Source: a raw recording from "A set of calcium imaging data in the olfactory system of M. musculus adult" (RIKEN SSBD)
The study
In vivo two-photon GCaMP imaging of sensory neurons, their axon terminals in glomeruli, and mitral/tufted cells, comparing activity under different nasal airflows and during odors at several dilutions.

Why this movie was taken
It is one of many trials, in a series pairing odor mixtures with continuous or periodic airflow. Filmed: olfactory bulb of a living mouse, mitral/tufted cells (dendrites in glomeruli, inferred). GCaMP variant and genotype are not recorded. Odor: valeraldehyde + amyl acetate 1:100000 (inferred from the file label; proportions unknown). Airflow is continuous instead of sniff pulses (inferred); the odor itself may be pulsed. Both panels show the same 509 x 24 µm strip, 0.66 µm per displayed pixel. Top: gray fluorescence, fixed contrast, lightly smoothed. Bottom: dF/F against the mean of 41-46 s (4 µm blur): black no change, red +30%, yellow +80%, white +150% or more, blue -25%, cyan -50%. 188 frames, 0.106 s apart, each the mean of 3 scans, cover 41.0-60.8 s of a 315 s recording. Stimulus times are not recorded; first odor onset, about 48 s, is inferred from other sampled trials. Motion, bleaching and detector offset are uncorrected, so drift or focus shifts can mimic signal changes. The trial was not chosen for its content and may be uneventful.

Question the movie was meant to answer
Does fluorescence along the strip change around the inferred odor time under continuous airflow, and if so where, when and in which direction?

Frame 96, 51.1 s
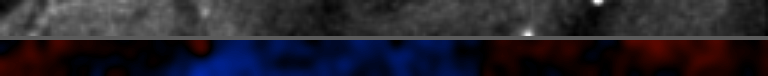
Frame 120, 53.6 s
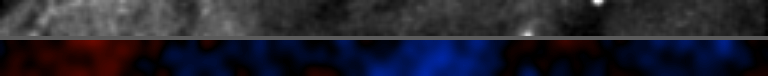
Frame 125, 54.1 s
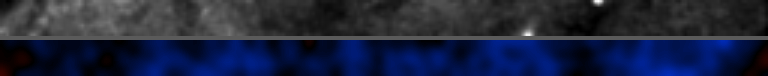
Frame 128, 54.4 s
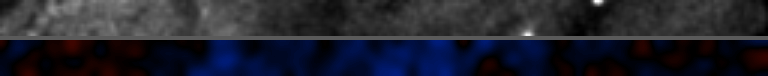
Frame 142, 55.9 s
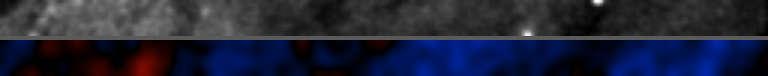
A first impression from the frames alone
Excited glomerular territories stay about 6% below resting calcium for nearly ten seconds. Frames: after a response lasting just over a second, the strongly recruited territories fall below the pre-odor level and stay mostly low, while the weakly excited bright end averages near baseline. Known: GCaMP decay alone would leave signal above baseline, not below. Inference: tonic input or transmitter release is reduced, or inhibition outlasts the response several-fold, in proportion to prior excitation. The notes report a similar deficit in a second continuous-airflow trial. Local blood-volume absorption is the main rival, because it would also follow active glomeruli and last for seconds; slow focus drift is less likely given the spatial match.

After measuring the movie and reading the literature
Odor-excited glomeruli dim below rest for seconds
After a brief odor response, the patches of one strip of mouse olfactory bulb that responded glowed roughly 3-7% less than before for most of the next ten seconds in 4 of 4 recordings (least clearly in one), while a bright neighbour that barely responded dimmed in only one; the cause is untested.

First, what could not be tested: there is no odor-free trial, calcium-insensitive channel, vascular signal or input imaging, so the cause is inferred, and two in-movie tests gave split results.

What is seen: in this strip, mitral/tufted dendrites in three glomerular territories brighten at 48.8 s for little more than a second, then fall below their former level. In the main movie patch and middle sit 5.2 +- 0.5% and 5.3 +- 0.6% low and the right domain 4.2 +- 0.8% low until the clip ends, while the barely excited left end is at +1.1 +- 1.1%. A deficit in patch and middle occurs in 4 of 4 movies, clear in 3 and weaker and partly recovering in 38; the right domain is clear in 2 of 4, and the left end is spared in 3 of 4. These are trials of one strip, probably one mouse, so no wider claim is made.

Could processing make it? Averaging, blur and excerpting do not create a negative step limited to responding domains. Baseline choice with slow decline could supply 1-2%, and in the main movie the pre-odor change shares the map (r = -0.67). One bright spot shrank slightly in 4 of 4 movies, so a small axial shift is not excluded. Unsubtracted offset makes the percentage uncertain and inflates map correlations.

Is it neural? For: it starts as the response ends and is near its deepest within a second in patch and middle, and its fractional size steps at the response edge in 2 of 4 movies. Against: no significant edge step in the other two, including the main one. Sniff-locked signal shrinks selectively in movie 40 but not in 38, where the left end loses most. The right domain, excited as strongly or nearly so, has a smaller deficit per unit response in 4 of 4, so the reader's 'in proportion to prior excitation' is only loosely right. I put lowered ongoing activity at about 55% and local blood-volume or scattering change at about 30%; vascular responses to odor have been quantified 3-7 s after onset.

The record has no paper text and the likely source, Iwata 2017, could not be read. The nearest paper opened reports below-baseline mitral/tufted calcium with reduced glutamate, scored up to 0.5 s after the odor. What remains is the long duration after brief excitation, a new case of a known kind. Two closer leads could not be opened. A special link to airflow sensitivity passed its needed test in 1 of 2 periodic movies and stays unlikely.

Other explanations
1. Local blood-volume or scattering change after activity (about 30%). For: follows active glomeruli, lasts seconds, could scale mean and sniff signal together; no edge step in 2 of 4 movies; odor vascular responses have been quantified 3-7 s after onset, overlapping this deficit. Against: edge step in 2 of 4, near-maximal at once in patch and middle, smaller deficit in the strongly excited right domain in 4 of 4. Not testable here.
2. Bleaching or slow baseline change as main cause (about 5%). For: pre-odor change on the same map in 1 of 4 movies (39, r -0.67; others +0.06, +0.05, -0.12), incomplete recovery. Against: pre blocks vary by about 2% (up to 3% in 38) and the change is a step after the odor.
3. Axial focus shift (about 5%). For: one bright spot smaller in 4 of 4, slight texture rise in 4 of 4. Against: other spot about level, loss confined to responding domains in 3 of 4. Lateral motion is negligible.
4. Airflow change after the odor valve (about 5%). For: left-end sniff amplitude 0.84 +- 0.09 in 38. Against: 0.99 +- 0.07 in 40; deficit also in 2 of 2 continuous trials. No flow trace.
5. GCaMP decay alone: excluded, it cannot cross baseline; it can delay the right domain's dip.

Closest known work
Nearest opened: PMC8059884 (passages): two-photon glutamate and calcium imaging of mitral/tufted dendrites. Same: calcium below baseline in glomeruli, usually with reduced glutamate, input adaptation proposed. Differs: suppression scored during odor and up to 0.5 s after it. What is left as new: a deficit of about 10 s after a response of about 1-2 s, in the glomeruli just excited, under both airflow modes, in one strip. PMC8474650 (opened): mitral/tufted output adapts to pulses 6 s apart more than input; concerns evoked responses, not resting level, in the passages read. PMC3578271 (opened): odor-inhibited juxtaglomerular cells, with fast recovery after odor end. PMC13116878 (opened): resting glomerular activity depends on airflow and differs between glomeruli; no brief-odor aftereffect in passages read. PMC6405955 (opened): glomerular calcium with capillary flow, for the vascular rival. PMC4585128 (opened, a check, search terms did not match; abstract): 30 s odor habituates later responses through reduced input. Not openable: PMC3761593, Patterson 2013, odor afterimage (title in a check, tried) and PMC6666444, Lecoq 2009; either may already report this.

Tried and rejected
Sniff-amplitude test of neural loss against dimming: movies 40 and 38 disagree and uniform scaling predicts a similar drop, so not discriminating. Sharp-edge test: passed in 2 of 4, not in the main movie; direct edge-width fits were unstable in 38 and partly in 39, so not used. Strict proportionality to odor response rejected. Lateral motion and slow drift as main cause rejected. Raw gray-panel percentages not used for size because the black level is unknown.

